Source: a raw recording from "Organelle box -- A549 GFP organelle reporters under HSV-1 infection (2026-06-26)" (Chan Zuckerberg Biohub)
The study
Live A549 human lung adenocarcinoma cells, each well carrying one GFP-tagged organelle marker, are left uninfected or infected with mCherry-tagged herpes simplex virus 1 (HSV-1) at MOI 3 and imaged on a spinning-disk confocal every 3 h.

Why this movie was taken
It is one of 32 infected fields (wells B1 and C1) filmed with this marker, alongside 9 uninfected fields (well A1), as part of a systematic collection; it was not chosen for what it shows. This field is in infected well B1. Top left: GFP-tagged NPM1, a nucleolus marker, as a maximum projection that may not span the cells' whole depth. Top right: label-free phase reconstructed from brightfield, one plane. Bottom left: the virus's mCherry, which fills infected cells, one plane. Bottom right: Hoechst (DNA), one plane. There are only 7 frames, at 0, 3, 6, 9, 12, 15 and 18 h after virus was added; cells can move, divide or detach unseen between them. Scale 0.352 µm per pixel. Contrast is fixed, with gamma 0.7 for fluorescence, and the brightest parts can saturate. Bleaching, drift and focus are not corrected. Fields of one well may overlap.

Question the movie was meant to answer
Do the NPM1 signal, the DNA stain, cell shape and viral mCherry change over 18 h after HSV-1 is added, and if so when and in which cells?

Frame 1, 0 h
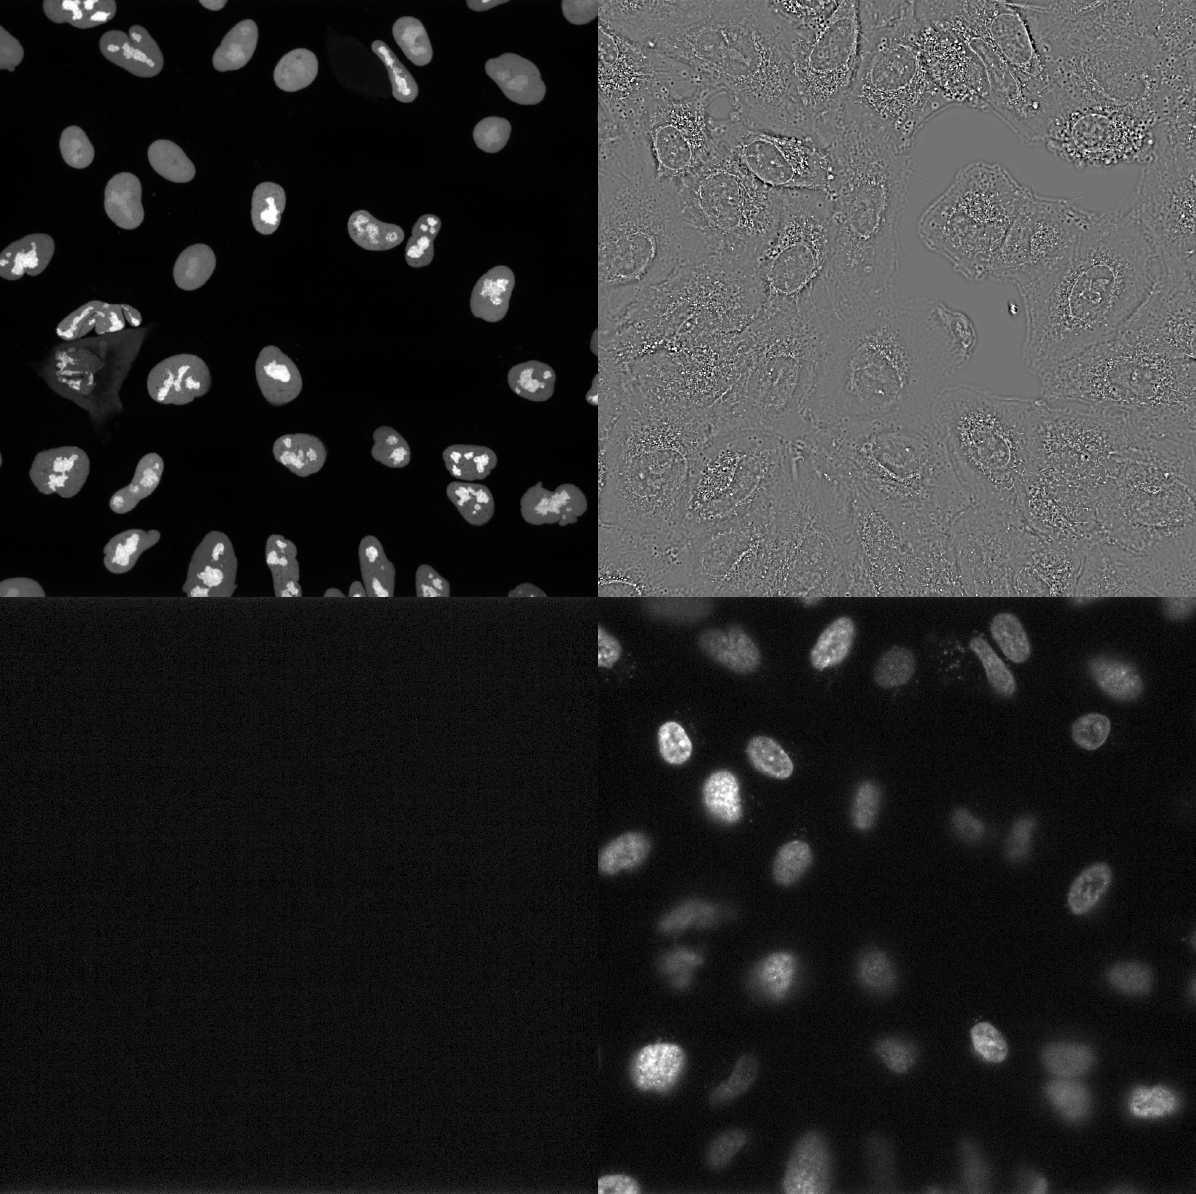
A549 cells form a flat, nearly confluent sheet with one open gap, and their nucleoli are the structures under test. NPM1 concentrates by phase separation in the nucleolar granular component, where it helps assemble ribosomal subunits, while a smaller pool exchanges with the nucleoplasm. HSV-1 replicates its DNA in the nucleus. In other work its replication compartments push host chromatin toward the nuclear edge and nucleolar proteins are redistributed, so the experiment asks whether NPM1, DNA and cell shape change as viral mCherry accumulates.

At 0 h no cell has detectable mCherry, as expected before viral genes have been expressed. The cells are spread, with granular perinuclear cytoplasm, and most nuclei are smooth ovals with DNA throughout. In many, NPM1 fills large, irregular nucleoli above a dimmer nucleoplasm.

The starting population is not uniform. Several nuclei, mostly in one part of the field, hold nearly even NPM1 with only faint nucleoli; this could be a stress or expression difference, or nucleoli missed by the projection, but is too early to credit to virus. One angular cell has NPM1 in its cytoplasm and streaked fragments around lumpy DNA, probably from abnormal division or a leaky nucleus. These cells need tracking individually.

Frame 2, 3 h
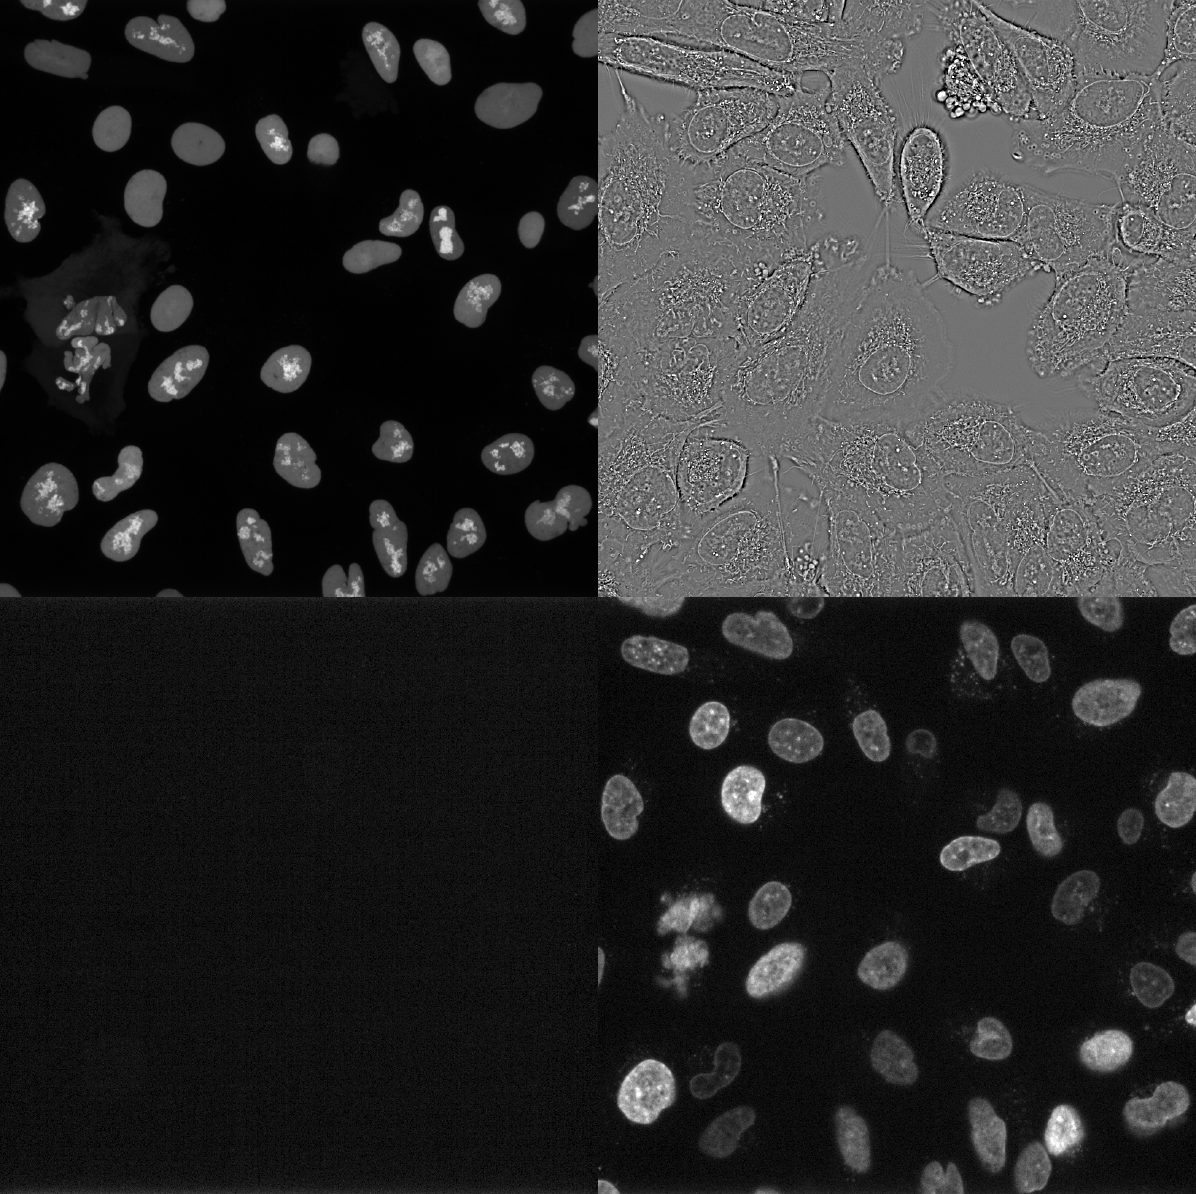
The nucleoli are loosening while viral expression is only just emerging. Many of the compact NPM1 masses seen at 0 h are now clusters of small granules, though at least one nucleus near the gap keeps large, smooth nucleoli. Bleaching could dim NPM1 but would not break up its outline. In the nearly even nuclei the faint nucleoli have almost vanished, which favours real dispersal of NPM1 over nucleoli missed by the projection.

Nucleoli in two uninfected fields filmed the same way stay smooth and compact at 3 h, so imaging or Hoechst stress alone is unlikely. Virus is the likelier cause: in other work the HSV-1 protein UL24 is enough to redistribute NPM1 (PMC3019417). mCherry is barely above background in just two cells, a bean-nucleus cell and a teardrop-shaped one at the gap, and their DNA is already pale and rim-weighted. Other nuclei show no consistent margination; their sharper texture is mostly focus.

The angular cell has spread, and the neighbouring lobed nucleus now also has NPM1 in its surrounding cytoplasm, probably from a failing envelope or abnormal division. Cells have moved into the gap. One cell is blebbing; it has scattered DNA specks but no clear nucleus, as it did at 0 h, so its damage probably predates infection.

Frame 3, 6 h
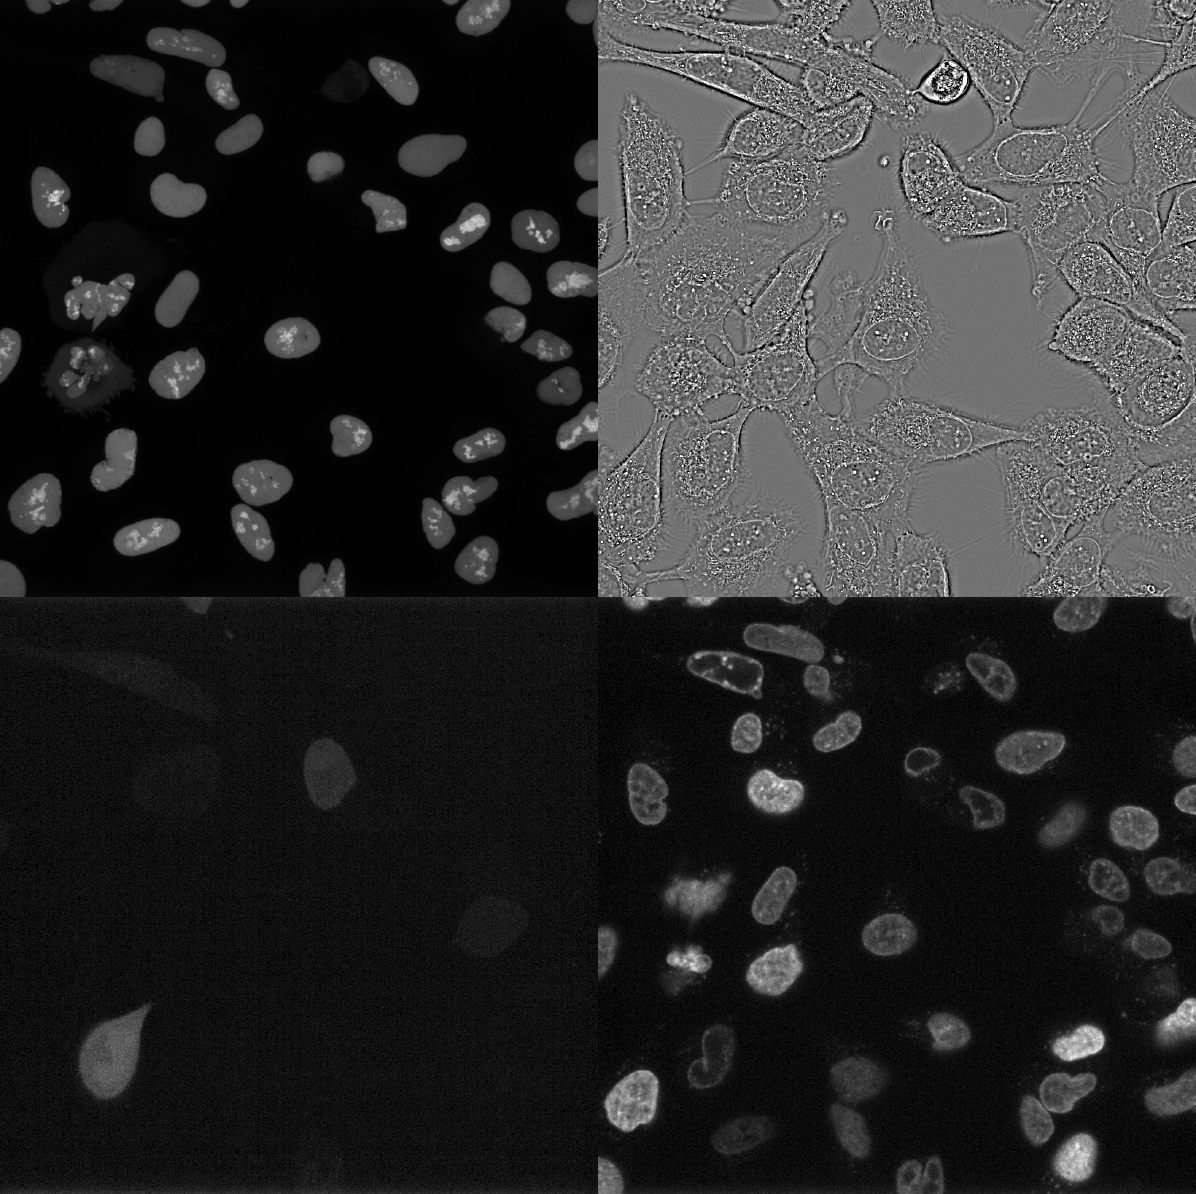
Viral gene expression is now plain, at very different levels in different cells. mCherry fills one teardrop-shaped cell strongly, a compact cell beside the gap less so, and a few others only faintly. In the brightest cell, the bean-shaped nucleus has lost most of its NPM1 granules and its DNA is drawn into a rim. The compact cell and a faintly positive elongated one also have even NPM1 and a DNA rim around a pale interior, as expected if replication compartments push chromatin outward, though no viral DNA marker shows them.

Even NPM1 alone does not identify reporter expression: several such nuclei remain mCherry-negative. Many negative cells retain granular nucleoli.

The sheet is opening as cells narrow and retract, positive and negative alike; open ground has roughly doubled since 3 h. Two uninfected fields close their gaps over the same hours, so retraction probably belongs to the infected well, either in cells whose reporter is not yet visible or through signals from infected neighbours. The two lumpy nuclei now lie in separate cytoplasmic outlines, both without mCherry. The blebbing cell appears to have become a rounded body with dim, even NPM1, DNA specks and no clear nucleus; it is probably dying, also without mCherry.

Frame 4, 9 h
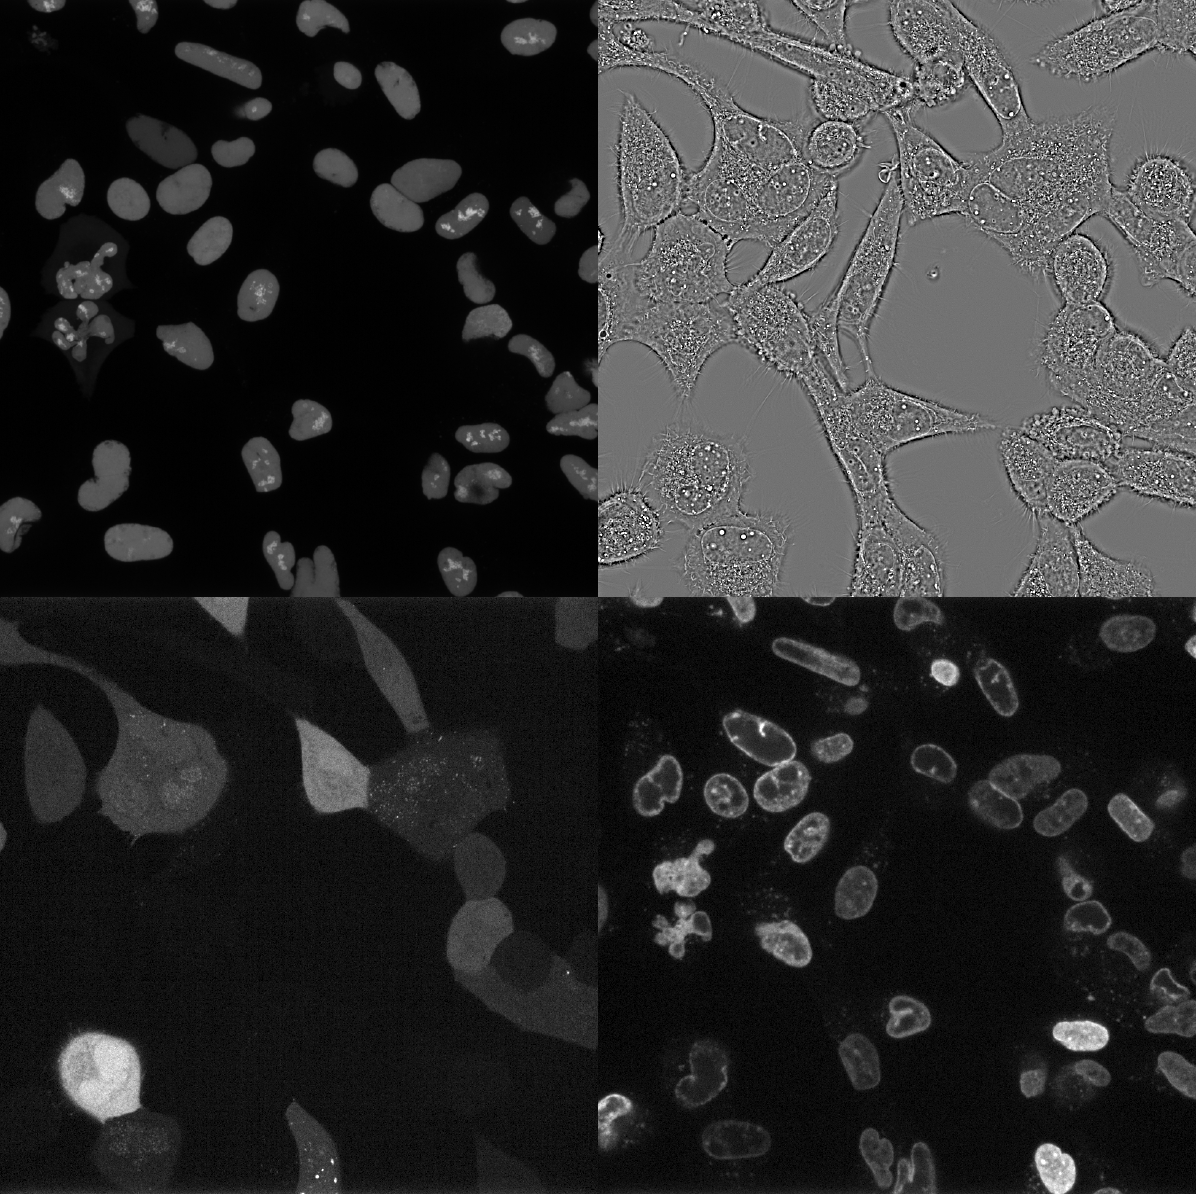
Viral expression is now visible in many more cells, and nucleolar NPM1 loss is tracking it more closely. Two nuclei that were granular at 6 h, one beside the brightest cell and a notched one at the lower edge, now hold almost even NPM1 as their cells' mCherry rises. A mCherry-negative neighbour of the notched nucleus keeps its granules, as do both lumpy nuclei, which argues against bleaching or general stress alone. NPM1 has probably left the granular component for the nucleoplasm as infection disturbs ribosome assembly.

The link is not all-or-none: a positive lens-shaped cell retains an NPM1 clump although its DNA is already rim-weighted around a pale interior. Rimmed DNA is now common in positive cells, consistent with expanding replication compartments.

Cells have probably fused. The elongated positive cell and a separate, fainter one below it at 6 h have been replaced by one long-tailed cell with nearly uniform mCherry and three nuclei. One nucleus has less than half the NPM1 of the other two, like the elongated cell's nucleus at 6 h, as if each came from a different cell. mCherry is also becoming punctate, finely in one broad cell and one nucleus, and as bright bodies at the lower edge.

The brightest cell has rounded up, probably through cytoskeletal and adhesion changes. Gaps keep widening around negative cells too.

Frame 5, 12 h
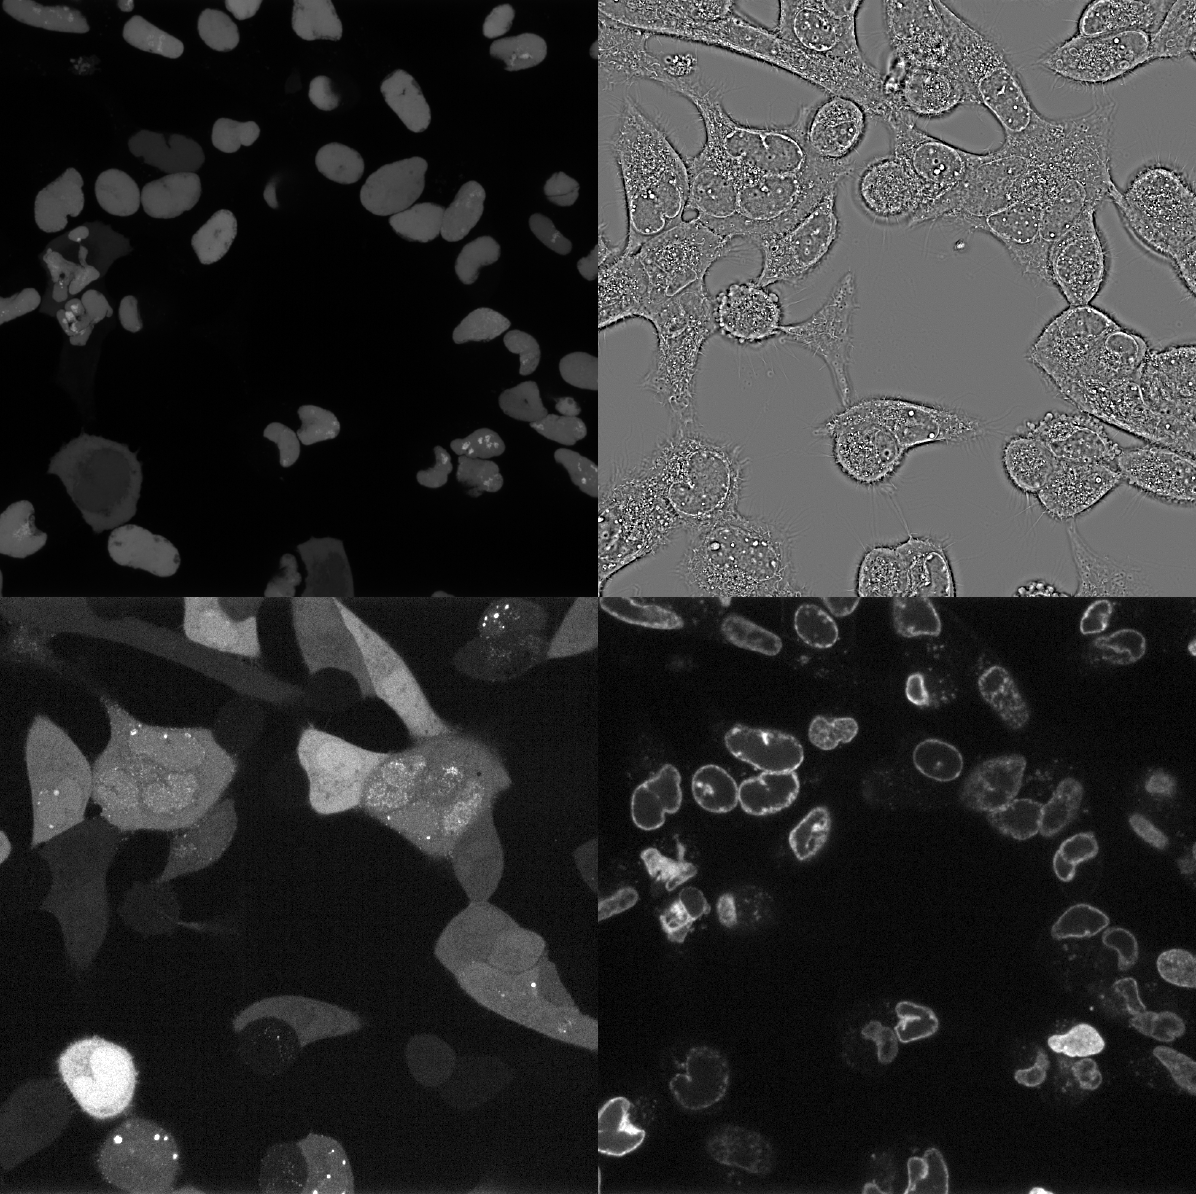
Infection is now expressed across most of the sheet, and nucleolar NPM1 has dispersed in most nuclei. mCherry has risen in most positive cells and appeared in new ones, while granules have vanished from many nuclei that kept them at 9 h; roughly a quarter still hold distinct ones. Weakly reporting cells are included in the loss, so dispersal need not wait for high expression. A nucleus with bright, unrimmed DNA in the blebbing cluster, without clear mCherry, keeps its granules.

A later step appears in the brightest cell and a positive cell at the lower edge: NPM1 is now higher in cytoplasm than nucleus. Bleed-through would not leave the mCherry-bright nucleus dark. Export or a leaky envelope could explain it, though the brightest cell's DNA rim persists.

In the rounded positive cell beside the brightest one, mCherry-bright bodies line up with NPM1-poor holes just inside the nuclear edge, probably viral protein assemblies. Granular mCherry now fills nuclei in both the long-tailed multinucleate cell and the broad cell, which also holds three nuclei, so fusion is plausible there too. More cells have rounded up and DNA rims are sharper.

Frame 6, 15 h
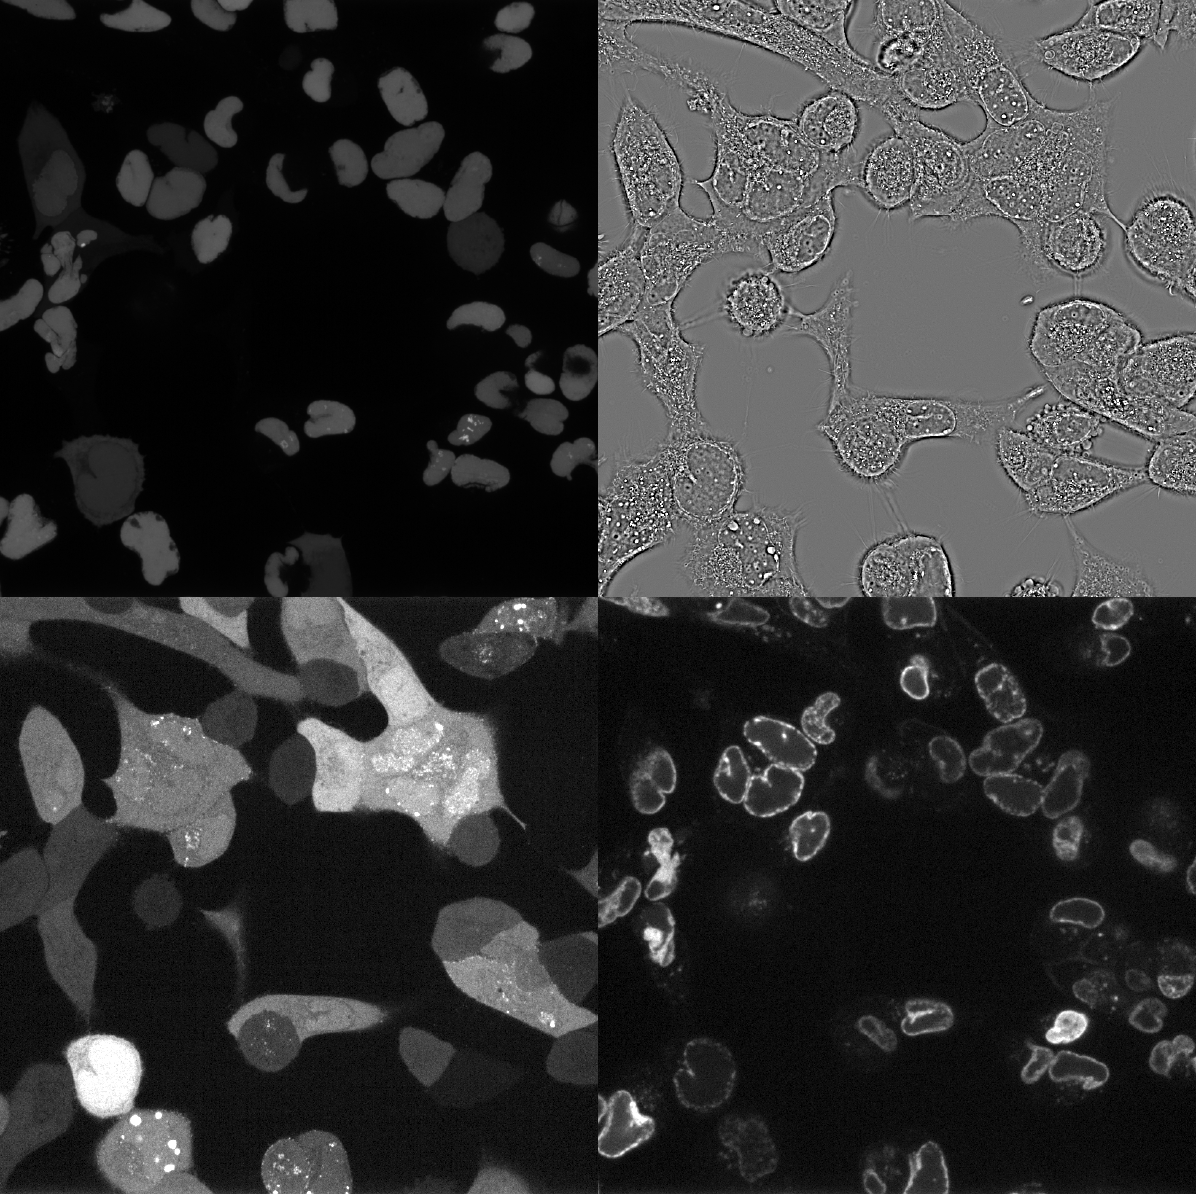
Infection has now overtaken most of the cells that held out. mCherry has risen across the sheet, including around the two lumpy nuclei, whose NPM1 granules have mostly dispersed while their DNA stays clumped. The bright-DNA nucleus in the blebbing cluster is still the clearest exception: its cell lacks clear mCherry and it keeps its granules, consistent with viral activity driving dispersal, but a small pale hollow has opened in its DNA.

NPM1 escape from the nucleus is spreading too. The lens-shaped positive cell now has NPM1 in its cytoplasm at about half the level of its nucleus, which has dimmed by more than half since 12 h, so this cell is caught partway. A weakly positive cell that has rounded up beside the broad multinucleate cell carries NPM1 almost evenly throughout. Escape therefore does not require strong mCherry; a leaky envelope or altered transport could explain it.

At the lower edge, the mCherry-bright bodies have enlarged and fill NPM1-poor holes just inside the nuclear outline, so they probably exclude NPM1. In a neighbouring cell the nucleus curves around a pocket of granular cytoplasm holding smaller mCherry clusters, possibly a separate assembly site. Granular mCherry has intensified in the nuclei of the broad multinucleate cell but thinned in the other, where focus may contribute.

